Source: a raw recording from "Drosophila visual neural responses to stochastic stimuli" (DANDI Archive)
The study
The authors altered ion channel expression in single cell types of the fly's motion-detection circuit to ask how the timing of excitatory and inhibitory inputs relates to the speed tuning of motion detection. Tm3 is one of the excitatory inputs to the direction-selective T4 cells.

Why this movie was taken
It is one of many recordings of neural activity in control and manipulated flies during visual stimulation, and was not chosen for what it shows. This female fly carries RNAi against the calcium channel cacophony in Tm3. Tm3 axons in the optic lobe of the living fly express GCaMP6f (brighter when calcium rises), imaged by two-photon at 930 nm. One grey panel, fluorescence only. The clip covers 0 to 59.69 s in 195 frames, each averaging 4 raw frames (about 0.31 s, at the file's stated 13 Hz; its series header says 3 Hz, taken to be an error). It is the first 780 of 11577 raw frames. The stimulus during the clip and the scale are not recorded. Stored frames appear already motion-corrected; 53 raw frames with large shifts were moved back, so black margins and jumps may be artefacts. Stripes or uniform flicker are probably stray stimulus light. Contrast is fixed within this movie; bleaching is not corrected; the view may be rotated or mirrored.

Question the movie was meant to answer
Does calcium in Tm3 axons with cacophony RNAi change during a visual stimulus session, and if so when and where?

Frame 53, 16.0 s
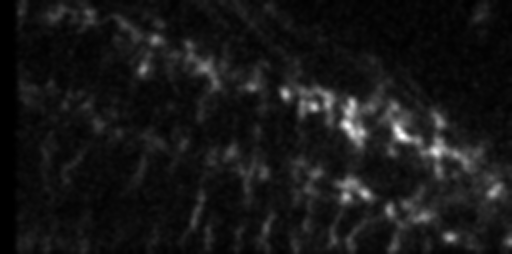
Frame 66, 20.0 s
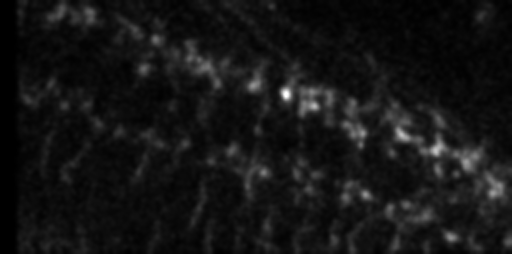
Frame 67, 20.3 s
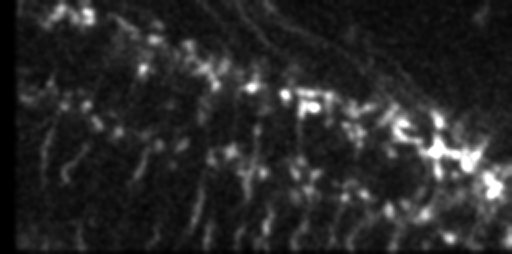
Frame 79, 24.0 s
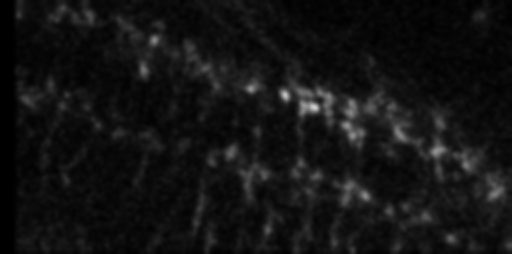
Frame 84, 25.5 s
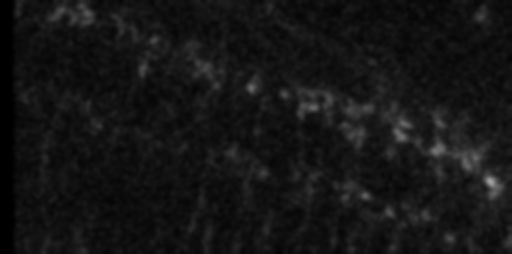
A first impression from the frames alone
Tm3 terminals share light onset, then split into light-sustained and light-suppressed groups. Seen: at each of seven flashes boutons in both layers rise in the same 0.3 s step. The farthest bouton then holds a plateau until the haze ends, while the clump and its neighbours fall below their dark level and recover after light-off. The isolated varicosity is conspicuous in the dark at 18.5 and 20.0 s. Established: Tm3 is an ON-pathway cell, so a dark-phase gain is not simple ON behaviour. Inference: different position relative to the screen, surround inhibition or adaptation could split them. Tilt in depth is the main rival, because the tissue often shifts in the dark.

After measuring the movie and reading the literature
Light flashes leave some Tm3 terminals bright, most dim
In one fly, each of seven two-second light flashes first brightened nearly all the Tm3 nerve endings together, but then 57 of 67 bright spots sank below their dark level while a few at one end of the row stayed bright until the light went off (the count of dimmed spots depends on how stray light is removed).

What could not be tested comes first: there is no stimulus log, receptive-field map, other flash length, red marker or control fly with the same flashes. None of the five other movies has these flashes. The mechanism is therefore inference, from one fly.

Tm3 is an ON-pathway cell (established), so its terminals should brighten at light onset, and 85-87 of 87 ROIs do so at each of seven flashes. Then they diverge. The farthest right bouton goes to 7 times its dark level, is still at 4 times when the light ends, and loses 60% in two frames. Only 6 of 67 bright ROIs end above 1.2 times dark, 5 of them at the right end; 57 of 67 are below dark, 29 of them under 0.7. Recovery takes about a second after light-off. Chosen on three flashes, 34 of 36 suppressed ROIs are also below dark in the other three.

How many are suppressed depends on stray-light removal: 29 of 67 under 0.7 with full correction, 26 with local background, 12 with about half, 4 with none. The strong cases are secure; the weak ones are not. Tissue shifts in the dark, but the result holds in still frames, moved and still dark images match at 0.98, and the clump keeps its pattern while dimming. The right end's pattern match is poorer (0.83), so depth movement there is not excluded. Suppression also weakens over the flashes, which suggests adaptation at the start of the session.

The reader's 'two groups' is too strong: it is one hump with a thin tail. Position gains support from a later part of the movie. Among 34 outer-layer ROIs, those preferring an event at frames 132-137 over one at 162-166 stay lit in flashes (Spearman 0.82; 0.69-0.82 under all haze treatments; best of 34 spatial shifts). Against it, the inner layer follows weakly, two other events show no relation, and a few terminals break the rule. I infer that receptive-field position sets the sustained part and that a surround or biphasic filter pulls the rest down (about 50%), with a shared filter of varying gain the main rival (about 33%).

The source paper could not be read beyond its abstract. The nearest precedent opened is Tm9, where opposite-sign full-field responses were put down to receptive fields off the screen. This is most likely a new case of that known kind; what is left as new is the cell type and the link to a later staggered event.

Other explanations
1. Same Tm3 filter everywhere with differing gain or adaptation (about 33%): nearly all show the onset transient; ratio correlates with onset gain (0.69, a check, shared denominator); suppression weakens over flashes. Against: gain alone cannot turn a fall below dark into 4x dark; a variable sustained term is needed.
2. Tilt or depth movement (about 9%): motion is phase-locked and the right end's local dark-light pattern match is only 0.83 against 0.97 for dark halves. Against: moved and still dark images match at 0.98 (dark-light 0.88), the clump keeps its pattern at 0.93 while dimming, and the effect holds in still frames. Not excluded at the right end without a red marker.
3. Stray light or over-subtraction (about 5% for the strong cases): many weak suppressed cases depend on it. Strong cases survive: 4 of 67 are <0.7 with no correction, and 26 of 67 with local background. The off-layer spot (481,18) reads 1.06 with full correction but 1.36 with none, which favours the full correction, though it lies near the background patch.
4. Slow indicator decay (about 2%): the far bouton falls fast only when light ends.
5. Effect of cacophony RNAi: cannot tell; no control has the same flashes.

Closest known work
Nearest: PMC8371135 (opened, passages): Tm9 terminals under 2 s full-field ON/OFF steps; a few respond to OFF with a calcium decrease, which the authors put down to receptive fields outside the screen; Tm2 and Tm9 calcium drops to ON bars. Same: the sign of a full-field response varies between medulla-cell terminals, probably with position. Differs: OFF-pathway cells, and no shared ON transient before the divergence in the passages read.
PMC13211874 (opened, passages): Mi1 under 5 s flashes shows a transient, a sustained plateau and return to baseline; fast ON and slow OFF subfield; C2 feedback lowers its gain. Same: transient plus plateau and a filter that can undershoot. Differs: Mi1, averaged.
PMC5737883 (opened, passages): cites recordings in which Mi1 and Tm3 keep a DC component 10-20% of the transient. Differs: no spatial split in those passages.
PMC8967382 (opened, passages): plateau responses of L1-L3. PMC7485980 (opened, passages): L2 calcium falls to light flashes then rises. Both other cells.
PMC4243710 and PMC5606228 tried, not in the collection.
Left as new: the cell type (Tm3 axons, cacophony RNAi) and the terminal-by-terminal link between sustained level and a later, spatially staggered event.

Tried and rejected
Motion as the whole cause (still frames, pattern match). Haze error for the strong cases (five treatments); not rejected for weak ones. Noise (dark-frame null; split halves). Slow GCaMP decay. A clean two-class split. A simple left-right gradient: 0.51 in the outer layer, absent in the inner. Excerpting and averaging: single plane, no projection; averaging 4 raw frames blurs onset timing but cannot make opposite plateaus; clipping affects 0.57% of pixels at a sample onset frame and 0% in late light or dark, so some peaks are underestimates. The clip is the first minute of a long session, so early adaptation may contribute. Repetition could not be tested.

